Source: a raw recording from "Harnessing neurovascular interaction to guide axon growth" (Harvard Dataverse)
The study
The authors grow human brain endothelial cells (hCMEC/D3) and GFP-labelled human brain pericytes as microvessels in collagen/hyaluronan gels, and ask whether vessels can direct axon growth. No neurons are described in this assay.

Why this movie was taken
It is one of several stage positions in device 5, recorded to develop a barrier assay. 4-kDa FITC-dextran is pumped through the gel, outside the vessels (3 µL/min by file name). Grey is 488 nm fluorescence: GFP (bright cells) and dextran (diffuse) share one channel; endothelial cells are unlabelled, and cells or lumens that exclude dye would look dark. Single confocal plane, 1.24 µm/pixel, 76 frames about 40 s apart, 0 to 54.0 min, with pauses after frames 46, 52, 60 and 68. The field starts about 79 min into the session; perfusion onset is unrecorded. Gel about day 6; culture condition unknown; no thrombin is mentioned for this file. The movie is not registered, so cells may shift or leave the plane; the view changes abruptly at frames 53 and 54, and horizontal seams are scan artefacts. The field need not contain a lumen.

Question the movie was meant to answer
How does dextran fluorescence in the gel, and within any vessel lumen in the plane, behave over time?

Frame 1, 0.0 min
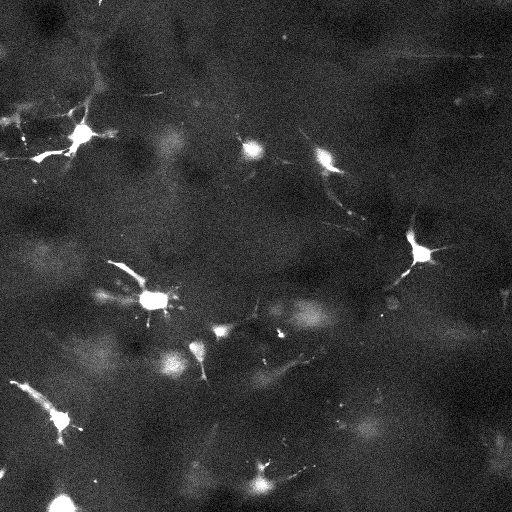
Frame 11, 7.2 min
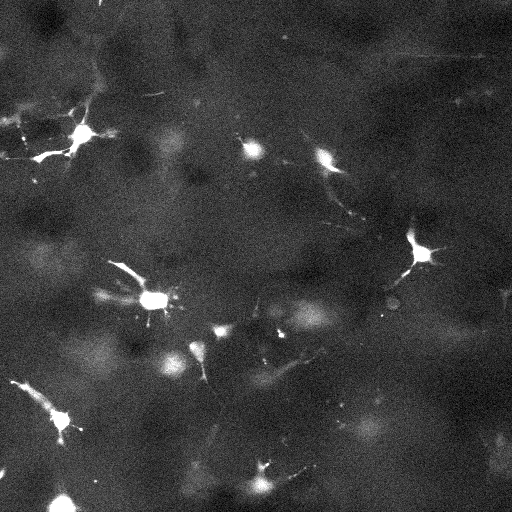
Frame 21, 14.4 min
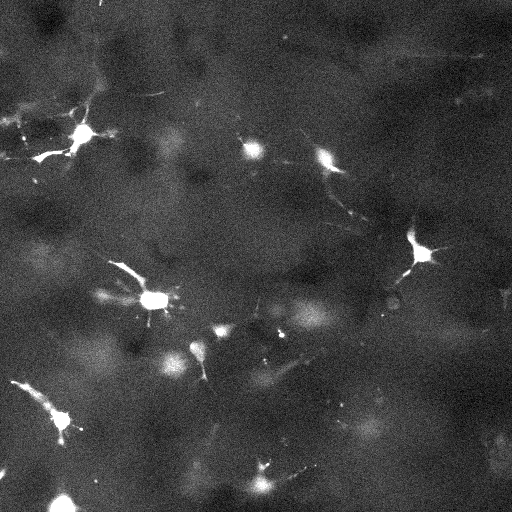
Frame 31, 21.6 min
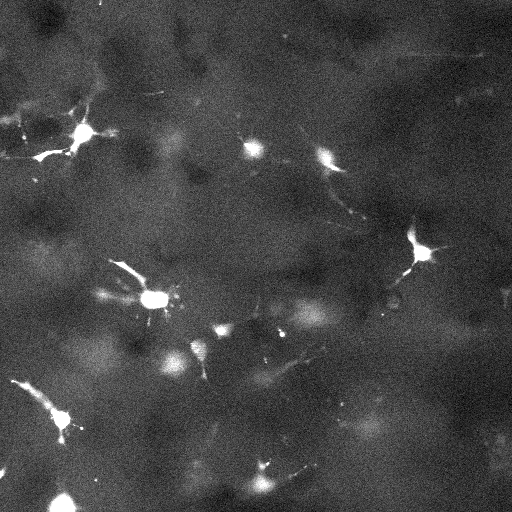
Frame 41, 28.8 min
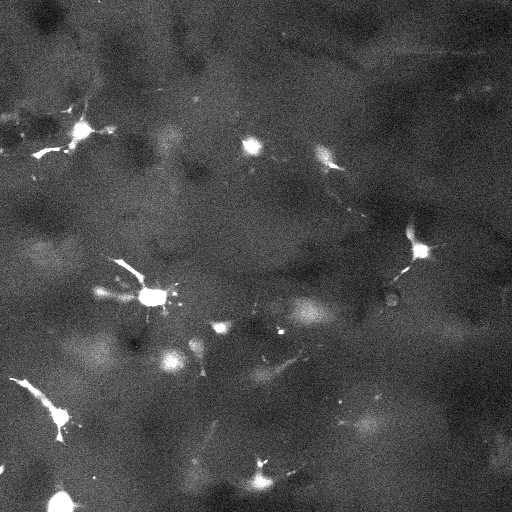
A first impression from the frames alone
Unlabelled cell with a ring-like compartment, apparently touched by a pericyte process. Seen: the right-hand pericyte's lower arm points straight at a small round body with a dark rim. As dextran fills the gel, the rim proves to be the centre of a dark cell with several tapering extensions, clear from about 43 min. The centre was visible at 0 min and lies near gel brightness at the end, with no sign of selective filling. Established knowledge: endothelial cells can form large vacuoles early in lumen formation, and pericytes contact endothelium. Inference: this could be an endothelial cell with a vacuole or early lumen and a pericyte attached. A dying cell's compartment, a nucleus with different background, or tracer-filled gel above and below would look similar in one plane.

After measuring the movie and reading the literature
A glowing round body inside a dark cell
In one cell, a small round body with its own green glow sits, in the one plane imaged, within an unlabelled cell that keeps dye out, with a pericyte process ending close by; because it outshone the gel at the start it was not an open young lumen then, and what it is remains untested.

Said first: no test here can identify the body or show contact. There is one plane, one channel and one example, and one measurement goes against my reading.

The structure itself is real. A round body about 16 um wide is brighter than its dark collar in 73 of 73 single frames, so averaging, registration and the spliced frames did not create it. As dextran brightens the gel, the collar proves to belong to a dark cell with tapering extensions. At the end the collar is darker than its surroundings in 12 of 12 sectors. Optical blur from other depths could still make a neighbour look enclosed. The pericyte's beaded arm ends near the upper edge of the dark cell, with a dark gap before the body. Closeness is seen; contact is untested.

The first reader suggested a vacuole or early lumen. A space in exchange with the gel should not outshine it, yet the body starts at about 1.8 times the gel and ends at about 0.75-0.8 times. Its approach to gel brightness is mostly the gel rising past it. With the collar subtracted as an estimate of haze, the body's excess is 34 at the start and 38 at the end, while that of gel goes from 9 to 69. In frames 55-76 the excess does not rise (slope -0.007; 0.56 for gel).

Against this, in frames 1-52 the excess rises about 10 levels, at nearly the gel's own rate (0.61 against 0.68), under every collar definition tried (0.44-0.61). GFP objects in the same frames drift in and out of focus by as much: one rises from 27 to 38, while the pericyte soma falls from 120 to 80 and later 29. Drift is therefore enough to explain the early rise, but it could also mask some late filling.

My reading, at about 50%, is a rounded or dead cell, or a pericyte fragment, in or against an unlabelled, probably endothelial cell that still excludes dye. A nucleus (20%), a sealed vacuole with retained contents (12%), an overlying dim cell (10%) and an exchanging compartment (5%) remain.

It was not found again in 5 movies (4 distinct regions), although the search was loose and only its top hits were viewed. Pericyte processes near dark bodies do recur and are expected.

The source paper describes dextran exclusion from multicellular lumens, not this. The nearest paper reports endothelial cells holding engulfed dead cells in 5.1% of umbilical vein cells. Shadow imaging and pericyte recruitment are also published. What is left is one unproven example of a known kind; a z-stack with CD31, nuclear and viability dyes and a red dextran would settle it.

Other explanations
Nucleus of the dark cell, including a dead nucleus that had bound dye: 20%. For: size, central place, mottled texture. Against: an unlabelled living nucleus is not usually brighter than its cytoplasm at 488 nm (established knowledge), and a dead cell should not keep a dark cytoplasm. Sealed vacuole or early lumen with retained fluorescent contents: 12%. For: round, full collar; endothelial vacuoles are established. Against: brighter than gel at the start, textured. Compartment exchanging with the gel, or gel above and below: 5%. For: the frames 1-52 slope. Against: 1.8x gel at the start, late slope near zero; a fading own signal plus dye entry could in principle cancel. Weakly GFP-positive round cell merely overlying: 10%. Against: the collar stays concentric through drift. Unassigned: 3%. Pericyte contact: closeness in one plane is seen; contact is untested.

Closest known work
Nearest: PMC6695441 (opened, passages), non-professional phagocytosis, with cell-in-cell structures in 5.1% of human umbilical vein endothelial cells given dead cells. Same: an endothelial cell holding another cell. Differs: homotypic, stained, not a brain co-culture; here neither engulfment nor cell type is shown. PMC8341626 (opened, passages): unlabelled cells seen as shadows in extracellular tracer; same principle, in vivo. PMC7307772 (opened, passages): pinocytic vacuoles forming lumens; same as the first reader's idea. PMC11219904 (opened, passages): GFP human brain pericytes recruited to endothelial tubes in 3D collagen; same contact theme. PMC12428674 (opened, passages): review naming endothelial cells as candidate clearers of dead mural cells. Left as new: only a single live example in a perfused gel.

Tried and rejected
Open filling lumen: made unlikely by starting brightness and the late flat slope, not excluded by the early slope. Gamma: at 1.0 and 0.5 the centre excess goes 43 to 38 and 22 to 33 while gel excess goes 12.5 to 66 and 5 to 63. First GFP control missed its targets (three of four positions at background); replaced by segmented objects. Random placement: 5.6% of non-bright points lie within 3 px of comparably dark areas; not a contact test because the site was hand-picked. Field 14 body: core-minus-ring slope -0.02 against 0.59 for gel-minus-ring, but with focus changes and a far fainter centre; not counted as a repeat. Search for hCMEC/D3 phagocytosis: nothing on point.

